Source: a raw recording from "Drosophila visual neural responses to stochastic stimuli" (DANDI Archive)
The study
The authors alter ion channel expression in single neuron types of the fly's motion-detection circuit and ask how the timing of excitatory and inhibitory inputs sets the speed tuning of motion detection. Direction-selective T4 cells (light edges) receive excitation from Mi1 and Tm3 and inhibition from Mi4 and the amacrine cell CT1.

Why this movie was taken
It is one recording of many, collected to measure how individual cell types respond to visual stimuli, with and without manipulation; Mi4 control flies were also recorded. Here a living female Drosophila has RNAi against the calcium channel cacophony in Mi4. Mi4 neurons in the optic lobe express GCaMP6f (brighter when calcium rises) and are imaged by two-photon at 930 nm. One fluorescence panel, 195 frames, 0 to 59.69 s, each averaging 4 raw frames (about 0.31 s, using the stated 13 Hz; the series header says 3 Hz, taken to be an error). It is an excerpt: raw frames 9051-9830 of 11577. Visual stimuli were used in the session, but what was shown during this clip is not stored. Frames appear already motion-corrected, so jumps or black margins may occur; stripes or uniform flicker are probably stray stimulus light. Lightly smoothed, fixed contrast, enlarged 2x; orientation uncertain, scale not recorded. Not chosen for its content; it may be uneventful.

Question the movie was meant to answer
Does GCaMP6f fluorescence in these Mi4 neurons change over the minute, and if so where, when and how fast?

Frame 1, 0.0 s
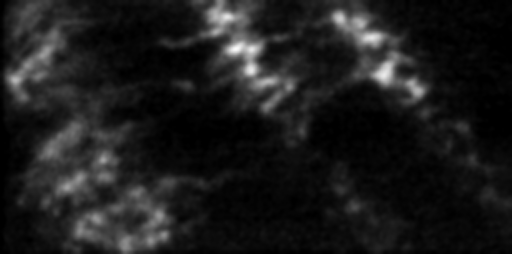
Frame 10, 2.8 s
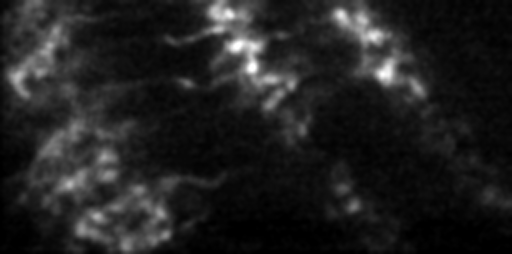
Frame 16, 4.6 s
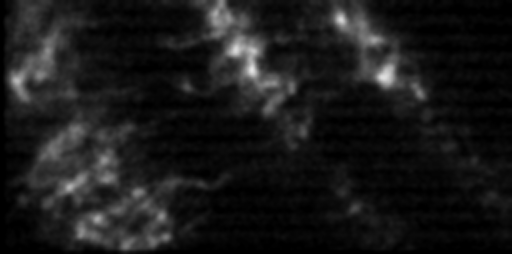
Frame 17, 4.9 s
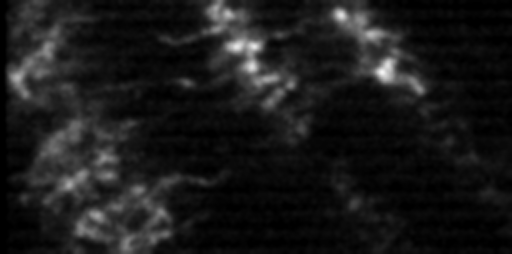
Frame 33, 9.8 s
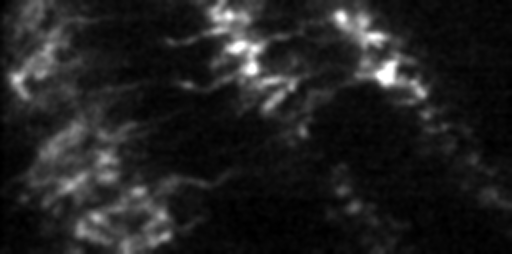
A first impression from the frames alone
The brightest arbor hardly follows the cycle that its immediate neighbour follows every time. Seen: the raised level exceeds the lowered one by under 5% in the largest patch but about 45% in the patch above it. The unsaturated rim also hardly cycles, so the display ceiling is not the whole cause. The patch has its own slow changes, such as dips near 1.5, 16.9, 23.7 and 52.6 s and a gradual recovery from 36.6 s. Inference: a column seeing different contrast, a compartment with high resting calcium or near-saturated indicator, stronger channel loss, or depth shifts masking a response.

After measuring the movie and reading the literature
One bright fly nerve-cell patch skips the rhythm
In one living fly's visual brain, most patches of Mi4 nerve-cell branches brightened in step about every ten seconds, probably with a visual stimulus, but 2 of 70 patches, including the brightest, showed almost no such rhythm, for a reason this recording cannot settle.

First, what could not be tested: the stimulus, receptive fields, depth, resting calcium and knock-down per cell are not recorded. The cause is therefore open.

What is seen: in 1 fly with cacophony RNAi in Mi4, over 6 cycles, 2 of 70 patches lack the 10.16 s rhythm that the tissue shares. Its high state agrees with flickering background light in 79.5% of frames against about 50% by chance, so it is probably stimulus-driven.

The first reader's contrast is right in kind. The patch above the largest rose 36.7%, between 24 and 45% in every cycle; the largest rose 1.5%, or 4.1% in never-clipped pixels. Clip-free frames give -0.4% and the brightest unclipped pixels -0.1%. After shift correction the bright pixels give 2.3 +/- 2.5% against 34.5 +/- 3.4% above, though a wider box gives 6.2 +/- 2.1%, so a weak cycle remains possible. The lower-right neighbour is the second lowest, less certainly; other weak patches, at 5 to 9%, still follow the cycle.

Averaging four raw frames cannot hide a 10 s cycle, and a fixed shared contrast cannot single out one unclipped patch. A single plane could hide a depth change, detector saturation in the raw file is unknown, and the one-minute excerpt says nothing about other stimuli.

The patch is not silent. With the common cycle and shift removed, one of 69 other patches matches it, an inner-strip spot 83 pixels away (r 0.78, next 0.41), and so does the fibre between them (0.52 to 0.67; control fibre 0.01). This is good evidence for one neuron with its own slow signal. But two of three fibre segments cycle by about 9%, not separable from a control fibre at 12.7 +/- 2.6%, and the spot shows 10.8% before subtraction. That speaks against a wholly undriven cell, unless neighbours' light explains it.

I put weak drive at about 38% and high resting calcium or a near-full indicator at about 35%. Brightness correlates with weaker cycling (Spearman -0.33), but patches nearly as bright cycle 12 to 15%, a dimmer one fails, and the dimmer first cycle fails too. Channel loss has no specific support: weak followers occur in 5 of 5 other movies, 3 of them controls, under unknown stimuli.

The source paper was unreadable. The nearest opened work is on Tm9 variability (PMC10882054); Mi4 wiring is also known to vary. What is left as new is one Mi4 example. Raw traces with the stimulus record and local receptive-field mapping would decide.

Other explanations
(1) High resting calcium, partly saturated GCaMP6f, or bright non-responding indicator in the patch: about 35%. For: brightest patch; brightness correlates negatively with modulation (Spearman -0.33, p=0.005); the same neuron's fibre and spot seem to cycle more than the patch. Against: patches nearly as bright cycle 12 to 15% (M2a, M2b); the dimmer neighbour (3344 units) also fails; in the first cycle the baseline is lower (about 3400 v 4000) and the change is still -0.2%.
(2) Depth shifts cancelling a response: about 12%. For: no reference label; sharpness -1.22 SD and x shift 0.77 SD between states. Regression on sharpness and image components gives -1.4 +/- 3.0 in the patch, but also cuts the patch above from 37 to 10%, so it removes calcium signal and tests nothing. Against: residual uncorrelated with shift or sharpness (|r| up to 0.04); cancellation would be needed in six cycles.
(3) Stronger cacophony loss in this cell: about 10%. For: genotype. Against: weak followers also in control flies. Untested per cell.
(4) Display ceiling alone: under 3%. Saturation in the raw detector is untested.
(5) Non-Mi4 labelled cell: a few percent; untested.

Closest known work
Nearest: PMC10882054 (opened, passages read): Tm9, one per column, varies in receptive-field size and temporal response, with variable wiring. Same: columnar medulla neurons of one type differ. Differs: Tm9, not Mi4; no unresponsive cell beside a strong one. Left as new: one Mi4 example in one manipulated fly, cause unknown.
PMC12957902 (opened): review; Mi4 and Mi9 connection numbers vary. Same: predicts variable Mi4. Differs: wiring, not responses.
PMC8371135 (opened): Tm9 variability passed to T5; keeps neurons above a response-quality threshold of 0.5. Same: weak responders are ordinary in such imaging. Differs: Tm9, T5, CT1.
PMC6823504 (opened): full-field stochastic stimulus, 13 Hz, Mi1 ROIs. Same: method. Differs: no such result.
PMC5604087, PMC2262942 (not opened): GCaMP effects and calibration.

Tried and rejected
Display clipping and in-plane motion as causes: rejected. Lagged response: best lag 0 s, r 0.37; shifted epochs give no larger change. Regression on image components as depth control: invalid. Transient then dip in the lower-right patch: not reliable (0.14, p=0.06). A first claim that the arc fibre shares the missing cycle: withdrawn, since its cycle equals a control fibre's within error. Inner-spot background subtraction: unreliable (-9%). Searches found no report of this in Mi4.

